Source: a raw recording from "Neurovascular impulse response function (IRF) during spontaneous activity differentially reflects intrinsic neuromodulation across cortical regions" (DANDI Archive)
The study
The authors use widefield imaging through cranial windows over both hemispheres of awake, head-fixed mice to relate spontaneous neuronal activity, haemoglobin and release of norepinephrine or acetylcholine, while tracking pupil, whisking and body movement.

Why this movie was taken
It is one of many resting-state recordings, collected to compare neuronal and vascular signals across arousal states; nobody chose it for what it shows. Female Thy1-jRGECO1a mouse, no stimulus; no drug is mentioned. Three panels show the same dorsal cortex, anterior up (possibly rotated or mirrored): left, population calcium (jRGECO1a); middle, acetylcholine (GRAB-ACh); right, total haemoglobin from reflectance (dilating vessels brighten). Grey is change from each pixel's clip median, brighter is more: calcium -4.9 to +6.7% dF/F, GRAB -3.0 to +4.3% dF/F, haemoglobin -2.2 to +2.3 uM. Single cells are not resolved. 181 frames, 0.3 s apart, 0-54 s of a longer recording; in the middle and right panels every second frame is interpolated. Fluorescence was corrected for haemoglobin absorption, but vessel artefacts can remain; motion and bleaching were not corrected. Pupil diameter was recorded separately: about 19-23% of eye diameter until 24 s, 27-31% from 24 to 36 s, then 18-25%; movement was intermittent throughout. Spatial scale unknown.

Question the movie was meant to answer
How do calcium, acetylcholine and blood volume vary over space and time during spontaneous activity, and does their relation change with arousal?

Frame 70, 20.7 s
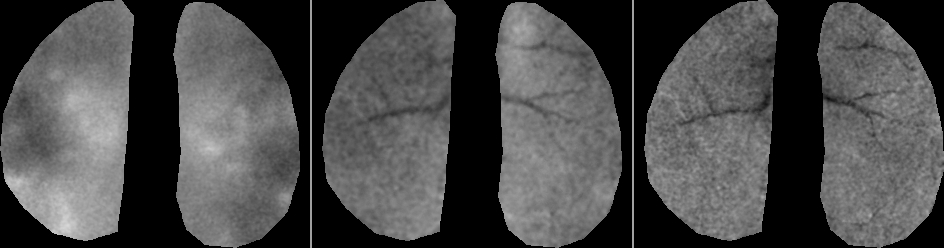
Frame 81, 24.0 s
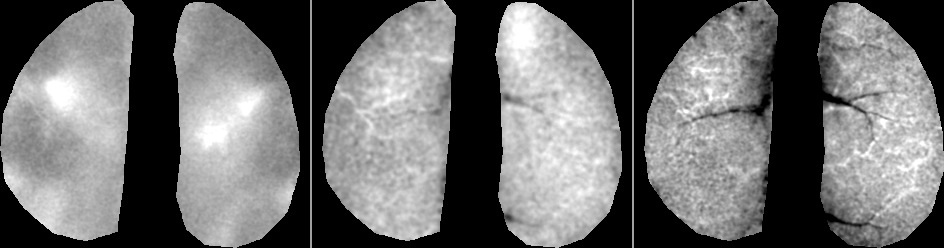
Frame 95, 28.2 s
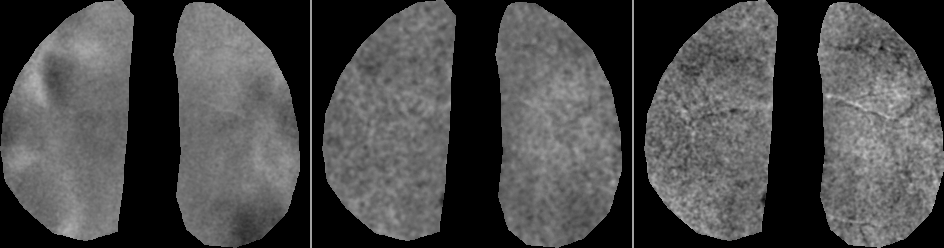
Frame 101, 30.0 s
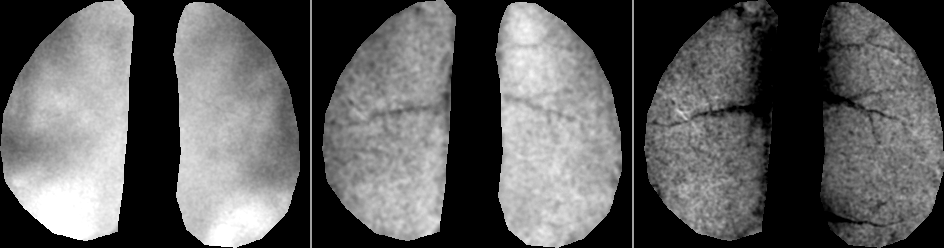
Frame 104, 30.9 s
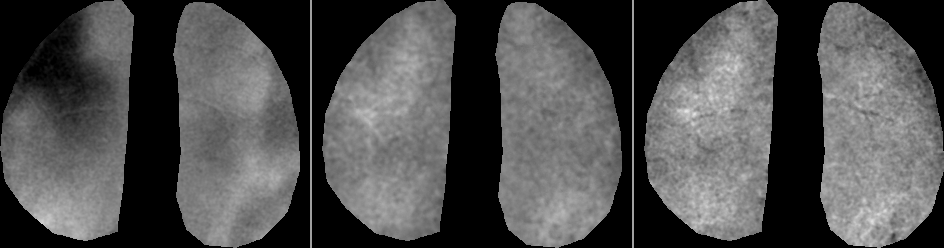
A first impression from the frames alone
A lateral territory stays dim or falls silent on both sides while most other cortex is active and acetylcholine is high or rising. Seen: at 20.7, 24.0, 24.6, 41.4, 45.6 and 49.2 s, and more faintly at 39.9 s, jRGECO1a is near or above its median over medial, central or posterior cortex. A mid-lateral patch is relatively dark in much the same place, usually on both sides. When lateral cortex fires hard (4.5, 38.4, 54.0 s), acetylcholine is low. At 47.7 s the same opposition (lateral silent, paired medial foci active) appears before acetylcholine rises. The notes describe weaker coupling of lateral firing to acetylcholine, but not a recurrent patch that opposes the rest. Known: movement and neuromodulation change sensory cortex by area, and can remove synchronous slow bursts. Inference: a cholinergic or movement-linked state may specifically reduce synchronous lateral somatosensory firing, so lateral and medial cortex act as opposed modes rather than merely independent ones.

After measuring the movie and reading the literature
Side cortex joins acetylcholine pulses least, bursts less
In five short recordings from two resting mice, when acetylcholine rose the side of the cortex brightened less than the middle and its quick activity swings usually became smaller, but it was neither switched off nor running opposite to the middle.

What cannot be tested here comes first: whether acetylcholine causes anything (no manipulation), whether the patch is barrel cortex (no atlas), and whether fine movement explains it (movement exists only in two-second means).

The first reader saw a mid-lateral patch stay dark on both sides while other cortex was active and acetylcholine high, and proposed opposed lateral and medial modes.

The relative dimness is real. In high-acetylcholine frames the lateral boxes lie in their hemisphere's dimmest third 54-59% of the time, against 30% at low acetylcholine. Raw calcium follows acetylcholine weakly there (r 0.30, 0.17) and strongly in medial cortex (0.71, 0.70). Weak lateral recruitment appears in 5 of 5 acetylcholine clips from two mice. But it is not silence: at the largest pulses, 24 and 40 s, lateral calcium is 1.5-1.9% above its own median. Nor is it opposition: lateral and medial signals correlate positively in all ten hemispheres (0.32-0.74), and negative coupling appears only after global-mean subtraction, which forces it. Frontolateral cortex is equally unresponsive.

Lateral cortex does not fire hard only at low acetylcholine; strong lateral frames have higher mean acetylcholine. What does shrink is fast variability. With the same boxes in every clip, it falls at high acetylcholine in 9 of 10 lateral boxes (8 at p <= 0.05) and never significantly in medial boxes, half of which rise. Lateral change is below medial change in 10 of 10 hemispheres, 9 at p <= 0.05.

A fair movement test, with acetylcholine averaged to the same two-second bins, weakens this but does not remove it: 8 of 10 lateral boxes stay negative, and in a joint fit the acetylcholine slope is negative in 8, the movement slope in 3. Two left hemispheres do not follow. One hemisphere of the single norepinephrine movie shows the effect too, so it is not shown to be specific to acetylcholine.

In the main movie the lateral-medial contrast survives haemoglobin and movement adjustment; in every acetylcholine movie it largely survives subtracting up to 20% calcium bleed (the lab reports 3-9%). Median subtraction and smoothing cannot produce it.

Best explanation, about 65%: ordinary area-specific arousal modulation. The nearest paper opened shows running correlating positively with limb cortex and negatively with barrel cortex (PMC5883328); suppression of slow fluctuations in whisker cortex by acetylcholine is cited in PMC7927912. What may be left as new is the regional contrast in spontaneous fast variability measured with acetylcholine. Lohani 2022 could not be opened and the source paper was not found, so this is a lead for full recordings, fine movement traces and muscarinic blockade.

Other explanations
1. First reader's opposed lateral-medial modes with lateral silencing (about 5%). Against: raw lateral-medial r is +0.32 to +0.74 in all 10 hemispheres of the ACh movies, and lateral is usually above median at high ACh. Negative coupling appears only after subtracting the global mean, which forces it.
2. ACh itself damps lateral fast activity through its receptors (about 20%). For: ACh predicts it better than 2-s movement (8/10 vs 3/10 negative joint slopes); barrel-cortex literature. Against: no manipulation; two left hemispheres do not follow after binning; the left side of the norepinephrine movie shows it too.
3. Movement topography alone: limb and trunk cortex is driven, lateral cortex is not (about 30% as a full account of the dim patch). It does not by itself predict falling lateral variability, and fine movement is unsampled, so it cannot be excluded.
4. Haemoglobin or vessel artefact (about 5%). Lateral r with local HbT 0.15/0.13, like medial 0.17/0.19; partialling changes the contrast little.
5. jRGECO1a bleed into GRAB (about 5% as a full account). The lab reports 3-9%. Subtracting 9-20% lowers all r values but keeps the lateral-medial difference and the lateral variability drop. It removes most of the effect in the norepinephrine movie.
6. Chance, box choice or frame selection (about 5%). Both clip halves agree in most boxes, but the boxes were chosen after seeing the main map.

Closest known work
Nearest opened: PMC5883328 (Effects of Arousal on Mouse Sensory Cortex Depend on Modality, Cell Rep 2018; passages). SAME: widefield, awake mice; running correlates positively with limb sensorimotor cortex and negatively with barrel cortex. DIFFERENT: voltage indicator, running/pupil filters, true hyperpolarisation, phasic SENSORY responses reduced in all areas tested, no acetylcholine, no map of spontaneous fast variability in the passages read.

PMC7927912 (nicotinic input to barrel cortex, Neuron 2021; passages). SAME: its discussion says cholinergic metabotropic signalling during whisking suppresses slow spontaneous membrane fluctuations in whisker cortex (citing Eggermann 2014, Meir 2018). DIFFERENT: cellular, one area.

PMC11177117 (same kind of preparation, Neurophotonics 2024; passages). SAME: jRGECO1a with GRAB-ACh3.0; high calcium-ACh correlation in secondary motor cortex; measures bleed. DIFFERENT: no lateral minimum in the passages read.

PMC10661869 (Lohani 2022, Spatiotemporally heterogeneous coordination of cholinergic and neocortical activity; attempted, not in the open collection). Nearest dual-imaging study by title; it may already show this. A lead only.

PMC13251989 (2026 ACh preprint; opened, no match for calcium, barrel or somatosensory).

LEFT AS NEW, if not in Lohani or the source: the simultaneous regional contrast in fast spontaneous variability (falling laterally, kept or rising medially) with acetylcholine.

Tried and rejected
Could processing have made it? Per-pixel median subtraction cannot change SD ratios. Global-mean subtraction does create negative lateral coupling, so it was not used as evidence. Spatial smoothing and 0.3-s calcium sampling apply to all regions and times alike; every second GRAB frame is interpolated, so r used every second frame, assumed to be the measured ones. The running-mean filter was varied from 0.9 to 3.3 s, and a frame-difference used: signs held in the main movie, but left lateral of rec_16137741 ranged from -0.11 to +0.30. The 54-s excerpt limits independent events (8-15 ACh peaks per ACh movie by a check, except 17 in rec_16137746). Widefield depth blur cannot be excluded, and motion was not registered.

Went against the reading: 2-s binning weakens or reverses some boxes; the left norepinephrine hemisphere shows the effect; frontolateral drops are not significant in 3 of 10 boxes (left rec_16137741 and both sides of rec_16137746); movement alone gives near-zero lateral change in the main movie (-0.05/-0.02). Found nothing consistent: delayed suppression (minimum lag r -0.07/-0.06 near -2 s), left-right desynchronisation (main 0.43 vs 0.53, rec_16137746 0.39 vs 0.23), fast lateral-medial correlation with ACh, a lateral trough at ACh peaks.

Correction: an earlier draft counted per-mouse boxes and called the norepinephrine movie nearly negative; fixed boxes are used now.

